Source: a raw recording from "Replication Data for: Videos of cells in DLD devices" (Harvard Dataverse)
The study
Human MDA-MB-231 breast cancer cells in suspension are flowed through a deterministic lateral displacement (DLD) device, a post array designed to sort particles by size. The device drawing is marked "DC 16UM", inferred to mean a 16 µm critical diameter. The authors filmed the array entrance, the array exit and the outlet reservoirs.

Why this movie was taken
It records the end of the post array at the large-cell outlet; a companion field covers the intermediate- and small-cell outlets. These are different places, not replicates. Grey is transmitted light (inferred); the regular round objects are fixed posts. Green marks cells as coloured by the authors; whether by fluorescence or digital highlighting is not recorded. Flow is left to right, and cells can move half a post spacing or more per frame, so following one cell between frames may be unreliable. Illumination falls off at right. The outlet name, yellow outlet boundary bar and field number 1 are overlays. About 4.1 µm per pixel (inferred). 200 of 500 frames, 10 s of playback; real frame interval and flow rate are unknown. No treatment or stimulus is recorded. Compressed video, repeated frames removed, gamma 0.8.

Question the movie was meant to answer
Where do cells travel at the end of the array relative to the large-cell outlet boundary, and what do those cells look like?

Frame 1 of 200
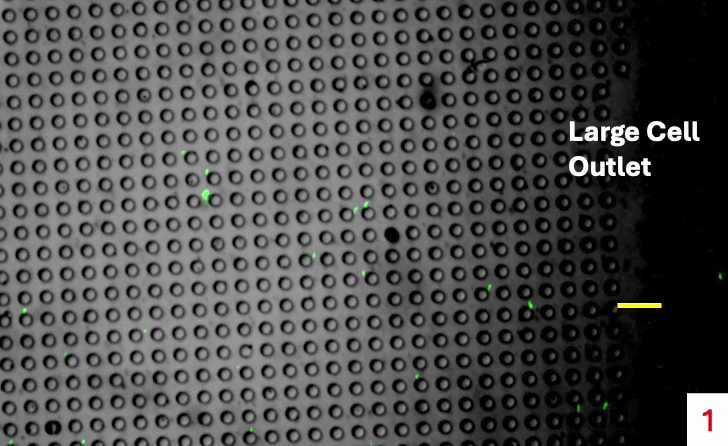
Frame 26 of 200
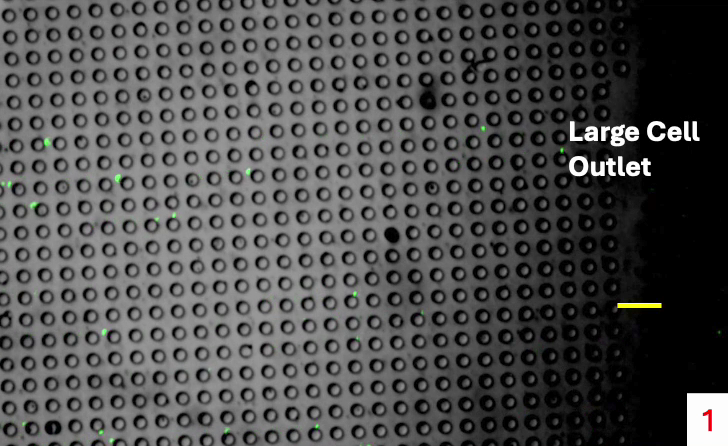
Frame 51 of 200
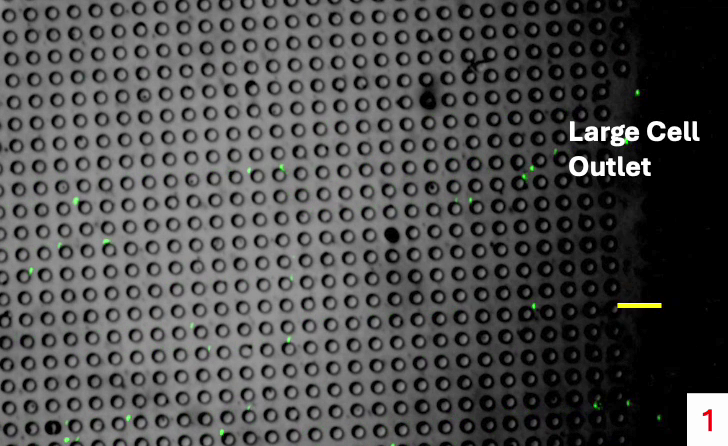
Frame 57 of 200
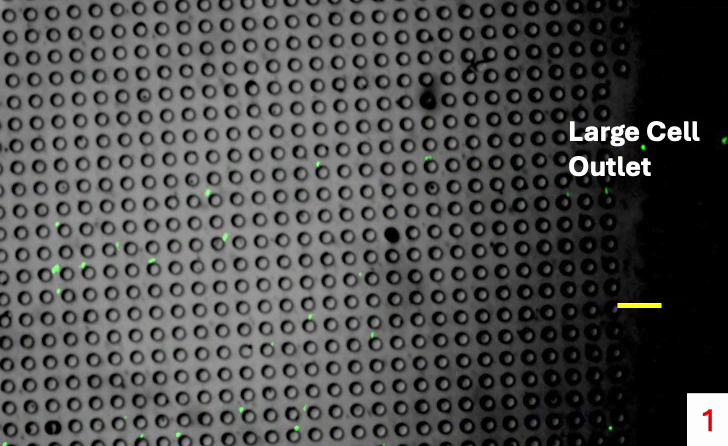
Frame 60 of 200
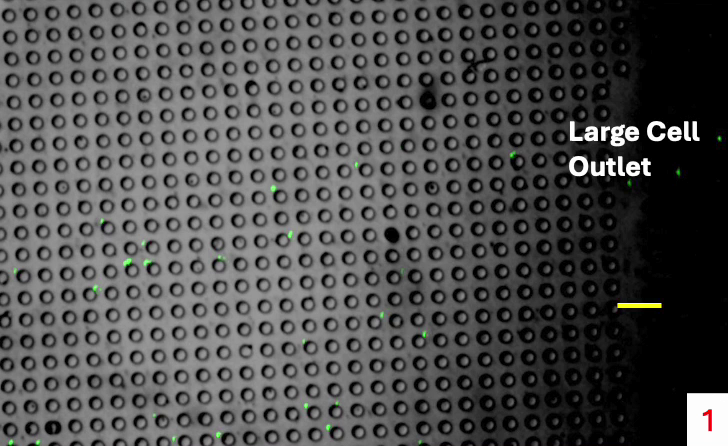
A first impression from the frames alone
Every cell that can be followed climbs in bump mode, yet cells leave the array spread across many lanes. Seen: bright, faint, broad and compact cells all climb close to the row slope, and no zigzag is identified. Even so, occupied lanes run from high on the large-cell side to far outside the bar, and exits occur on both sides in broadly similar numbers. Established: sustained bumping over a long DLD array should carry cells toward one wall. Inference: local full bumping and a broad final spread are hard to reconcile unless cells bumped only part-time upstream, were fed across a wide inlet, or this is a late section with a lower threshold. The exit pattern may then record upstream history more than sorting in this field.

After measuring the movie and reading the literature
All cells climb alike but leave widely spread
At the end of this cell sorter 116 of 117 well-tracked breast cancer cells are pushed sideways at about the same angle, so their broad spread of exit positions was probably already there before this stretch; why it was there could not be tested.

Untested first: the entrance of the same run, mid-array fields and the mask were unavailable, so the cause of the spread is inferred.

A DLD array sorts by making cells above a critical size ride along tilted post rows (bump), while smaller cells slip under a post once per period (zigzag). The first reader saw only bumping, yet exits in many lanes.

The observation holds for cells large enough to track. Rows climb at -0.056, one row per 17.9 posts. At the large-cell outlet 116 of 117 tracks bump, and 2,644 post-steps contain one net drop where 148 would be expected of zigzag. Injected zigzag cells were recovered in 74 of 79 cases, and a link-free map agrees. Lanes stay widely occupied in both halves of the movie, with similar crossings either side of the bar, for example 59 and 52.

The second field repeats it, 305 of 326, with an exception: at the lowest occupied edge 11 of 27 tracks are closer to zigzag. There a cell can be seen slipping under a post. Below lies a nearly cell-free band of about half a millimetre. Of cells heading for the small-cell outlet, 139 of 155 still bump.

Cells at intermediate positions would have to drop often if mixed-mode travel were still spreading them, and they do not. The spread therefore probably predates these fields, as the first reader inferred. It need not be a puzzle: most cells may exceed a threshold of roughly 12 to 16 um, and the record says cells distribute across the array on entry.

Results against a feed-only account: green area rises toward the large-cell side in both fields (rho -0.16 to -0.39), and drops cluster at one edge. Results against strong upstream sorting: the size trend weakens without the largest 10%, once to p 0.18; zigzag-like cells are not smaller by area; and lane phase does not follow area.

Could the data handling have made it? The crop sets the two-sided balance. Cells move up to about one post per frame, but net lane change over 20 posts survives that, as the injections show. Compression and the green mask limit size and small cells: only 34% and 53% of 4 to 9 px detections were tracked, so small zigzag cells could be missed. Frames are single raw views, not projections, and tracks in a lane are not independent.

The nearest paper opened, PMC13118485, describes a similar three-outlet array with broadened outlets and a finite sample stream. What is left is a track-level count in these cells: real, but ordinary device behaviour.

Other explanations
1. Mixed mode continuing here: contradicted for tracked cells; it does occur at the lowest edge of the second field.
2. Zigzag missed through aliasing or linking: injected cases recovered 142 of 156. About 5%.
3. Small dim zigzag cells: not excluded. Only 34% (main) and 53% (second) of 4 to 9 px detections are tracked, and the faint-peak correlation is contaminated by compression halos.
4. Earlier sections with higher thresholds: fits the size gradient and the edge drops; a uniform wide feed with fixed behaviour would put zigzag cells in all lanes, yet 10 of 13 net drops are at the edge. Against: one marked threshold, no mask, same pitch and tilt in both fields. Debris sits beside that edge, and one cell is seen slipping under a post just above it (frames 142-144), but of 8 abrupt steps located only 2 or 3 are near it. About 20%, inside the 35%.
5. Clusters or illumination making the size gradient: partly, since it weakens without the largest 10%.
6. Flow bending at the outlets: the swing is after the last posts, so it does not explain the spread inside the array.

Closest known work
PMC13118485 (opened in passages) is the nearest. Same: rotated square array with similar posts (50 um posts, 45 um gap), three outlets, discussion of broadened, overlapping outlet distributions, and a sample stream fed over three of ten inlet channels. Differs: microspheres and clusters, tilt 0.83 degrees, 8 um threshold, outlet probabilities. Left as new here: only a track-level count for MDA-MB-231 cells at the array end.
PMC9145823 (opened in passages). Same: classifies bump, mixed and zigzag modes and counts particles per outlet channel. Differs: airfoil posts and beads, no lane tracks of cells.
PMC10972160 (not opened, abstract): multi-section cascade DLD, relevant only to rival 4.

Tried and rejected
Faint-peak pair correlation as a test for dim zigzag cells: contaminated by halos. Lane phase (distance from the post) as a size measure: no correlation with area (rho -0.02 and -0.07). Net lane change over whole tracks, including the free region past the posts: 22 drops and 49 ups in the second movie and 1 drop and 2 ups in the main one; tracks were then cut at x 590. Zigzag-like cells being smaller: not seen, median area 20 px in both groups of the second movie. My first draft said edge drops were mostly near debris; the step locations do not support 'mostly'. Opening the entrance movie: not in the list.

